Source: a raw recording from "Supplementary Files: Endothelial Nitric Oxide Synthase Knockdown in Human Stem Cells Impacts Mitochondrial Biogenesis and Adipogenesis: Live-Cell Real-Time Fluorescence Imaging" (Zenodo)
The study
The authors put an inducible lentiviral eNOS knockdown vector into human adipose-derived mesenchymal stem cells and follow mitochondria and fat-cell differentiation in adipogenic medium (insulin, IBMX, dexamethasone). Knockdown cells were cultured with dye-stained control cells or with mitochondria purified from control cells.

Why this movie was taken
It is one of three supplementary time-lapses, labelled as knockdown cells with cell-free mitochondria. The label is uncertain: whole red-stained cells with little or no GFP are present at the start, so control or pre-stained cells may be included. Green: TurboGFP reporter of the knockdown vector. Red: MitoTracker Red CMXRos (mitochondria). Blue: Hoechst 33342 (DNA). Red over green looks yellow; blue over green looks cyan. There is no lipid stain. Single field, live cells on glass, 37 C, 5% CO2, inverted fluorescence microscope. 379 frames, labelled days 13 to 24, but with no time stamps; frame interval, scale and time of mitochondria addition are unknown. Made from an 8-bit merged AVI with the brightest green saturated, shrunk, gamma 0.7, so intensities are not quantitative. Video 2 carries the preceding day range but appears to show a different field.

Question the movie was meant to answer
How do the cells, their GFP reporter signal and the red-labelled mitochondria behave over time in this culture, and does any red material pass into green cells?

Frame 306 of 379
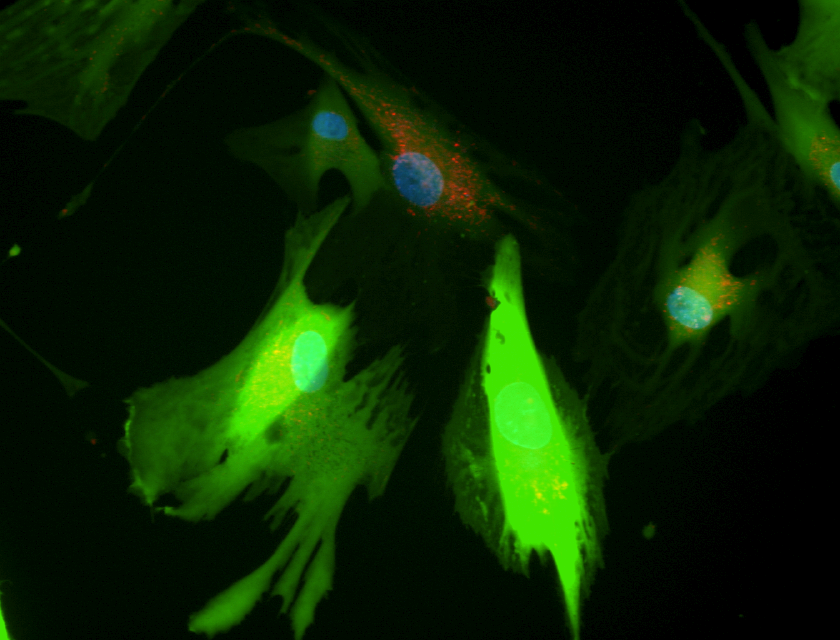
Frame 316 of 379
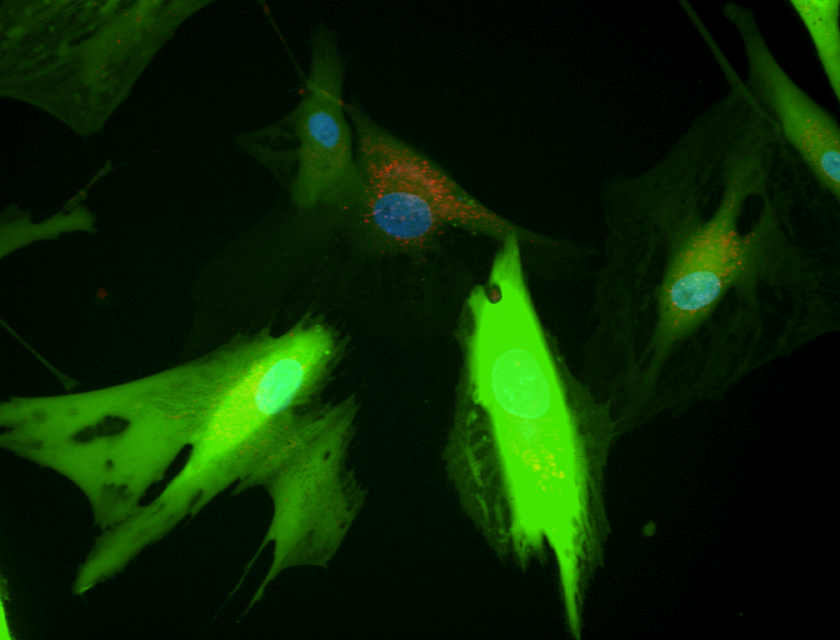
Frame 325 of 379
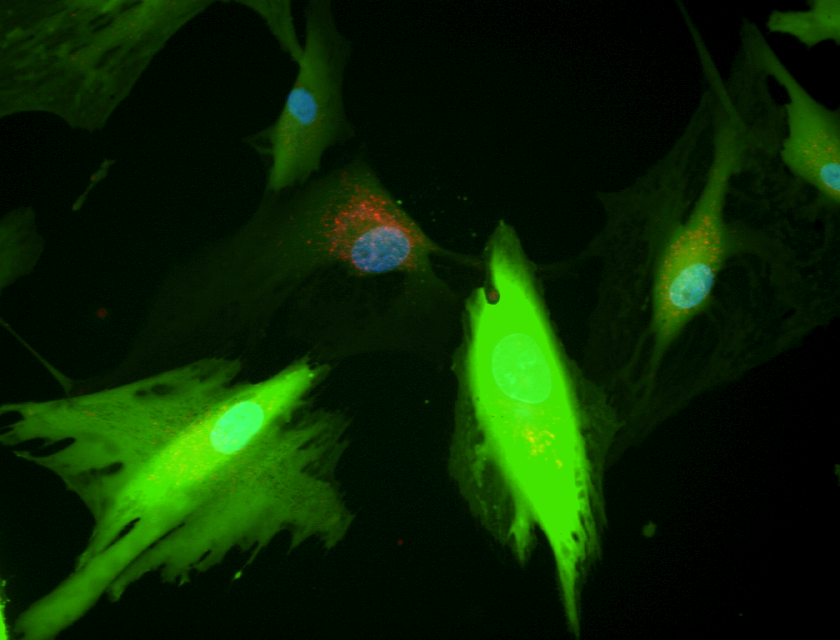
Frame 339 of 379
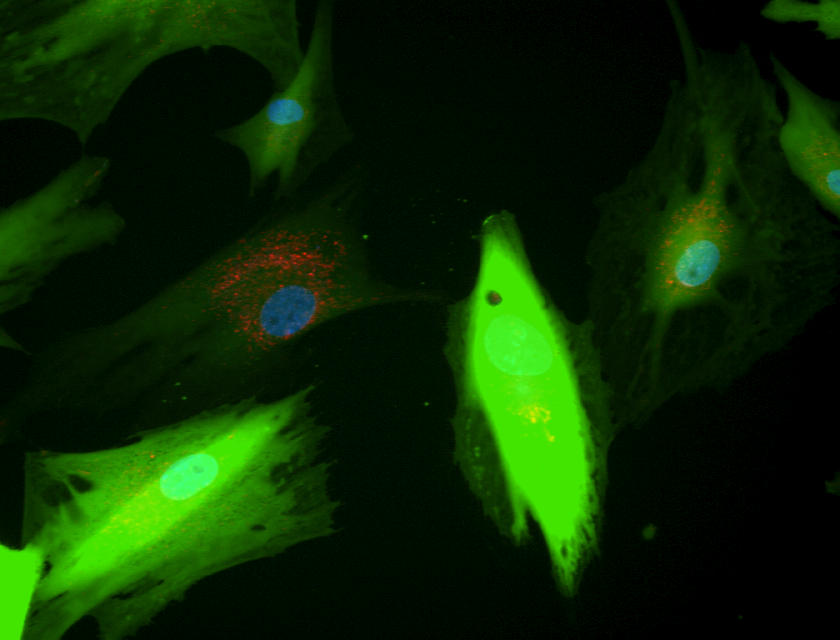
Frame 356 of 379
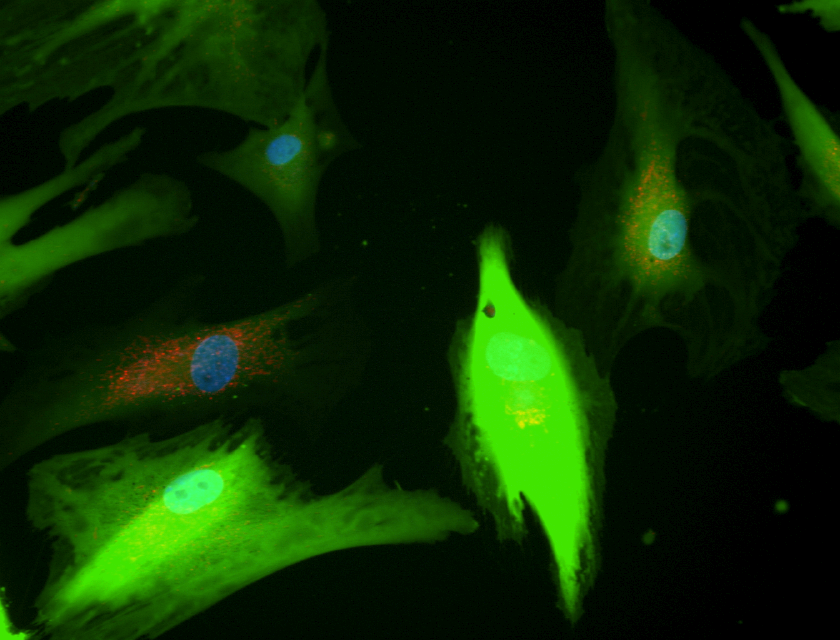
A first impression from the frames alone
The cell repeatedly wraps and reopens around another cell's remnant but leaves it behind. Seen: the edge flows around the clump, forms a closed-looking pocket (339), reopens (348-353), rounds again (357-360), and at 361 the clump is outside at nearly the same place. Established: phagocytosis can stall or reopen when a target is anchored, and cytoplasm can flow around adhesive obstacles. Inference: this is stalled engulfment or passive flow around a glass-bound remnant. It is also a clear example of apparent uptake in two dimensions that later behaviour contradicts.

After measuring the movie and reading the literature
Cell surrounds a neighbour's scrap but leaves it
In one film, one bright green stem cell flowed around a small red scrap shed by another cell, looked as if it had swallowed it, thinned out beside it and thickened again, and left it on the glass when the cell suddenly rounded up; whether it was ever truly inside could not be tested.

Not testable here: whether the scrap was ever sealed inside, and whether the cell was trying to eat it. There is one event, in one cell, in one movie, without z-sections, membrane label or unsaturated green.

The red object is a piece of another cell. In frames 212-241 a red-stained cell withdraws a process lying against the brightest GFP cell, and red material from its tip is cut off and rounds up at that cell's edge. For some sixty frames it sits outside.

From 306 the edge indents around it; by 337 green surrounds it in projection. The pocket is open in 31 of 31 frames of 306-336, ringed in 11 of 11 of 337-347, open in 5 of 5 of 348-352 and ringed in 8 of 8 of 353-360. Frames 350-351 are open at all 18 settings tried, but the reopening shrinks to those two at the lowest thresholds, and at the highest thresholds the first ring is itself mostly incomplete. The reopening is partial. Pocket green roughly doubles when the ring forms and does not fall back to open values. The wall thinned to a dim sheet; 'repeatedly' means twice ringed with one thinning between.

At 361 the cell collapses into a blebbing ball. The scrap remains within about 4 px by all three position measures, and the rest of the field changes normally. The separation follows from the collapse; it does not show rejection of cargo.

The proposed glass anchor is only partly right. Relative to an immobile speck the scrap drifted 5-11 px during wrapping, then stayed still after collapse. A slack tether would fit (inference).

I favour an extracellular scrap with cytoplasm spreading around it (55%). Gaps that open and fill without any visible clump occur in this cell and in the right-hand cell, so passive flow suffices. A sealed vacuole shed at collapse (27%) is a serious rival: the pocket stayed brighter than when open, it was ringed until collapse, fibres lead to the scrap and its rim green rose slightly (7 of 19 frames above the earlier maximum). A clump above or below the cell, ringed only in projection, is also possible (15%).

The source paper (PMC7914526) reads red in green cells as uptake and mentions no engulfment in the text read. The nearest work opened, PMC7948798, shows in 3D that wrapping protrusions in macrophages retract and leave a target uneaten; PMC8585483 shows failed uptake; PMC10349065 shows MSC engulfment with voids and z-stacks. What is left is one illustrative MSC case and a caution about scoring uptake in two dimensions.

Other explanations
1. Sealed vacuole, torn off or shed at collapse: about 27%. For: ringed in the 8 frames before collapse; pocket green in 348-352 never reached open values; fibres run to or beside the clump at 363-367; outer-side rim green rose from 0.024 (sd 0.004, frames 286-305) to 0.033 (sd 0.007, frames 361-379), 7 of 19 later frames exceeding the highest earlier one. Against: most of that green existed before wrapping, fibres fill the area, and the clump hardly moved.
2. Clump above or below the cell, enclosure a projection effect: about 15%. Two-dimensional widefield could produce the ring. Against: strong local loss of green shows cytoplasm displaced. For: no z data, and absorption or shading by the clump was not measured.
3. Intrinsic vacuole or lipid droplet: about 2%; the same red/blue object is followed in from outside.
4. Splice, drift or display artefact: about 1% for the sequence; saturation and gamma do affect all depth statements.
Deliberate rejection of cargo is not supported: separation coincides with whole-cell rounding and blebbing.

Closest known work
Nearest: PMC7948798 (opened by keyword): 3D imaging of macrophages; wrapping protrusions are 'highly dynamic and susceptible to retraction' and one red cell is not ingested because the protrusion retracts. Same: reversible wrapping. Differs: macrophage, opsonised target, 16-min films with z data.
PMC8585483 (opened by keyword): failed internalisation and 'popping' release of soft targets by macrophages. Differs: target squeezed out, no tether.
PMC3791455 (opened by keyword): macrophages must push a lamellipodium under surface-bound bacteria before engulfment. Same: adhesion opposes uptake. Differs: bacteria, uptake succeeds.
PMC5691206 (opened by keyword): spreading sarcoma cells internalise small particles; particles above about 5 um are not internalised because it takes longer than cell passage. Differs: aggregates, beads.
PMC10349065 (opened by keyword): MSCs engulf end-stage neutrophils, shown by cytoplasmic voids and z-stacks. Same: MSCs, voids. Differs: counted as uptake; reopening not in the passages read.
PMC10356898 and PMC7262594, opened by keyword: no reopening in passages read.
PMC9786993 (search abstract only): retraction-fibre structures carrying damaged mitochondria.
Left as new: only one MSC example of an enclosed-looking inclusion that thinned open and was later found outside.

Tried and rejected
My first draft said closed-pocket green was only slightly above its open value, as support for an open well. Measured over all groups it is at least double (0.18-0.19 against 0.04-0.09) and stays high at 348-352; claim withdrawn, sealed-vacuole odds raised.
Green-coat test: small rise, 7 of 19 frames above the earlier maximum; inconclusive, leaning slightly to rival 1. Before frame 286 a neighbouring green cell contaminates the background.
Clump position could have been biased by the dark pocket, since the first tracker subtracted green; red-only and blue-only tracking agree on direction, with a smaller shift in blue.
Uncorrected motion (20 px) includes 9.5 px stage jitter in y. Clump-nucleus correlation weak and uncorrected (-0.25 position, 0.32 step); not used.
Failed runs: memory error, first debris box was noise, crash on an edge speck. One literature search refused by the limit.

